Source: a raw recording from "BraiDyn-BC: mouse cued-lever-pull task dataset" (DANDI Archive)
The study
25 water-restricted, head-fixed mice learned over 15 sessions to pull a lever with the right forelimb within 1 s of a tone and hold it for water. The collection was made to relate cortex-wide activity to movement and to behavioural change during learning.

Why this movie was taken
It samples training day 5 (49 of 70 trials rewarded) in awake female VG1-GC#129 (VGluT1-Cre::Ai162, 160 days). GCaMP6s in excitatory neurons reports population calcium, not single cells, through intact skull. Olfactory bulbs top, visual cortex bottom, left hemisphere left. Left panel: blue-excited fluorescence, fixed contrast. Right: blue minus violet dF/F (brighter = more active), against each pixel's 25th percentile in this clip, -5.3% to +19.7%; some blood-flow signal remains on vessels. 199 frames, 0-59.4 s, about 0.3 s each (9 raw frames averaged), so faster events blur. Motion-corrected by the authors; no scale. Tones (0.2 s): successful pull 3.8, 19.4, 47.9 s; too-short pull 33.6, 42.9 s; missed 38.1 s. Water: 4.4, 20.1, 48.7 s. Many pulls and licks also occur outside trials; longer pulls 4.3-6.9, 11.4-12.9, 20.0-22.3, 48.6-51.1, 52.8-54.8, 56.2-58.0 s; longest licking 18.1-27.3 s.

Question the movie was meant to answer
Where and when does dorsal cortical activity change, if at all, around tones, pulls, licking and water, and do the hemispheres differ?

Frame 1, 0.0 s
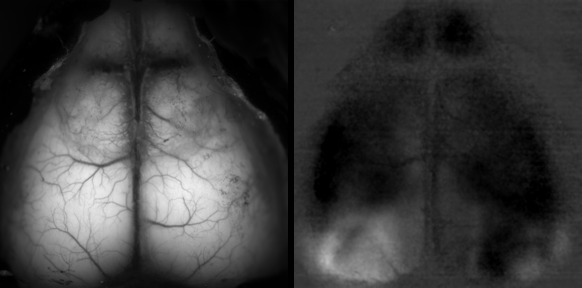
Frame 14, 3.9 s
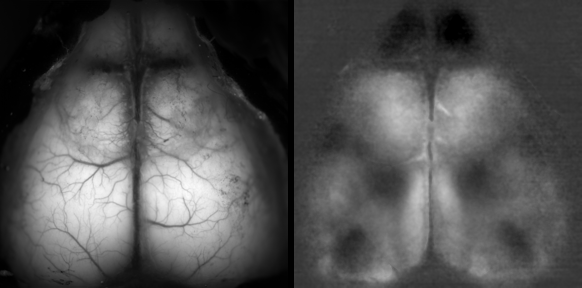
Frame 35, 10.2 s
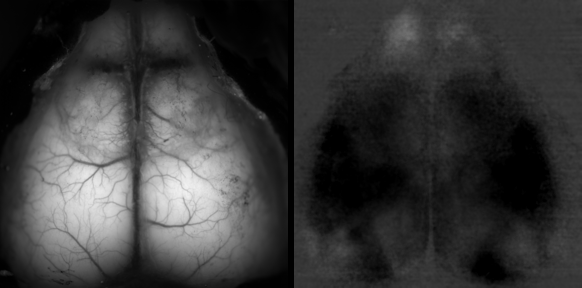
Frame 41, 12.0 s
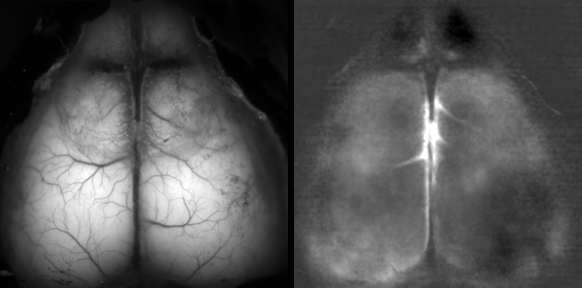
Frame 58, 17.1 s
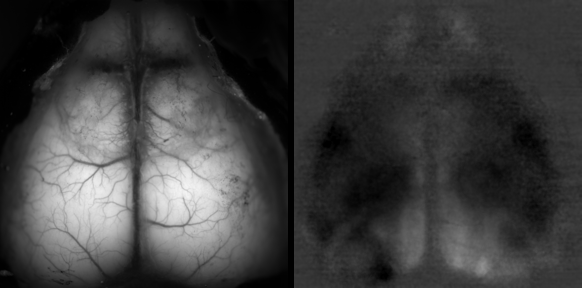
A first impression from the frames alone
Visual cortex often activates as a ring or arc around a low centre. Seen: the medial and posterior surround is active around a dark round centre on both sides at 3.9 and 28.8 s; the left shows an arc at 0.0 s; the right shows a ring at 59.1 s; a small darker centre remains inside the right patch at 59.4 s. At 17.7 and 52.5 s the right patch is filled instead. The notes discuss which side is stronger but not this internal geometry. Established: primary visual cortex holds a retinotopic map and is bordered by higher visual areas. Inference: rings could mean that higher visual areas or the peripheral-field representation are driven while part of primary visual cortex stays low, whereas filled patches mean the primary area has joined. That would make two kinds of visual event, possibly internal or movement-related versus light-driven.

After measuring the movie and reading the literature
A recurring quiet spot within mouse visual cortex
In one mouse working in darkness, activity over visual cortex now and then left a brief quiet spot in nearly the same place on each side in three recordings, but nothing shows that these rings are a separate kind of event from filled patches.

What cannot be tested comes first. These files hold no retinotopic map, gaze or full-rate frames, so neither the area nor the cause of the quiet centre can be named.

The quiet centre itself is seen. At 3.9 and 28.8 s the surround exceeded it by 3-4% on both sides in all eight directions, and at 59.1 s in seven. The patches at 17.7 and 52.5 s were filled, as described; the arc at 0.0 s was not a ring. Rings filled 12 left and 14 right of 199 frames, mostly in the first half of the clip, six of them on both sides at once. Blue light alone showed the low centre in 26 of 26 ring frames and the implied violet signal in none, so blood flow is unlikely.

The place repeats. Among 135 possible centres per hemisphere, the best lay about 80 pixels from the midline at nearly the same height in six of six hemisphere-recordings of this mouse, over three sessions. The same was true in one of three other mice, and not in two. Within the main movie, however, the best first-half sites scored nothing in the second half.

The claim of two event kinds is not supported. Centre and surround correlate 0.94 and 0.96, and their difference shows one continuous population on both sides. Low and equal-or-higher centres occurred around the same peak in 4 of 16 left and 3 of 15 right events. Surrogates keeping spatial components but scrambling timing gave similar ring counts (15.0 and 13.7). Against this, three of ten hemisphere-recordings preferred more than one component, day 8 exceeded its surrogates, and free-position holes were fewer than in surrogates everywhere. Surrogates also cannot explain why the patch exists. Rings were not linked to lever pulls in three movies. Light is improbable, as the paper states darkness.

Could processing make it? The 25th-percentile reference adds a fixed offset per pixel, which can tilt the contrast but not change it over time. Clipping matters at 24.9 s only. Averaging nine frames could turn a wave passing through the patch into a ring, and a one-minute excerpt makes counts unreliable; both remain open.

The inference, about three in four, is ordinary patchy ongoing activity with one loosely independent patch. An earlier decline of the patch after bursts may contribute, mainly on the left, but another mouse showed the reverse. The nearest paper opened reports bilateral ongoing activity with less bilateral monocular V1; the repeatable low centre is what remains new, in one mouse.

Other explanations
1. Two event kinds: surrounding areas driven with V1 low, versus filled with V1 joining (the reader's idea). Against: one-component contrast in both main hemispheres and mixed states in 4/16 and 3/15 events. For: 3 of 10 mixture fits, and the reproducible place. Border alignment untested. About 0.1.
2. Light-driven versus internal. Against: the paper states imaging in darkness with excitation shielded from the eyes. Leak and 850/910 nm LEDs remain. About 0.03.
3. Pull-related. Against: ring frames in pulls 4/12 and 5/14 vs null 4.8 and 5.6; no significant link in three movies (6 of 6 hemisphere tests). About 0.03. Eye movements untested.
4. Central patch declines sooner after a burst, as a contributor. For: lower centre at 0.3-0.6 s after peak, main L -0.68% (p<0.001), day 8 L -0.74 and -0.79 (p<0.001), day 7 L p 0.03-0.05, day 8 R p=0.017. Against: main R p 0.06 and 0.24, day 7 R p 0.14 and 0.42, #51 reversed (centre higher at and after peak), and the 17.4 s ring preceded filling. About 0.3.
5. Vessel or blood flow. Against: 26 of 26 ring frames lack a violet dip. About 0.03. A fixed illumination or skull feature would not change the sign of the contrast; but a place-dependent gain cannot be wholly excluded. About 0.04.
6. Display, baseline, averaging: see full report. About 0.05.

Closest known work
Nearest: PMC6510533 (opened, passages). Same: widefield ongoing activity in awake mice is largely bilateral, with monocular V1 less so, i.e. parts of V1 partly independent. Differs: retinotopically mapped, a visual task, no ring described in the passages read. Left as new: a small central patch that is low against its whole surround, on both sides, at a repeatable place.
PMC5218535 (opened, passages): eccentricity map centred in V1, surrounding areas with complementary coverage; visual stimuli, not ongoing activity.
PMC5883328 (opened, passages): V1 and LM follow arousal differently; voltage, over seconds, no ring.
PMC9534749 (opened, passages): saccades drive V1 with retinal activity blocked; possible cause, untested here.
PMC12894671 (opened, passages): spontaneous 5-Hz V1 and retrosplenial episodes, too fast for these frames.
PMC8242089 (abstract only): specialised region of mouse visual cortex, the 'focea'.

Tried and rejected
- Two classes by mixture model: rejected in 7 of 10 hemisphere-recordings; 3 of 10 prefer more than one component, one of them by a tie. Frames are autocorrelated, so BIC is approximate.
- Ring excess over surrogates at the fixed site: none in 4 of 5 movies; present on day 8 left and bilaterally, uncorrected.
- Free-position hole excess: none, real counts lower in 10 of 10; that detector's hits partly lie on the search-box edge.
- Pull-locked rings: none in three movies.
- Clustering to isolate a ring compartment: strips and a lateral patch, no ring; not a substitute for retinotopy.
- Post-peak dip: mostly left in this mouse, reversed in #51; several lags, uncorrected.
- Half-to-half repeat in the main movie: best first-half site scored 0 in the second half (10 vs 0 left, 13 vs 0 right), so within this clip the place is not independently replicated; the replication comes from days 7 and 8.
- Same place in mice #127 and #109: not found.

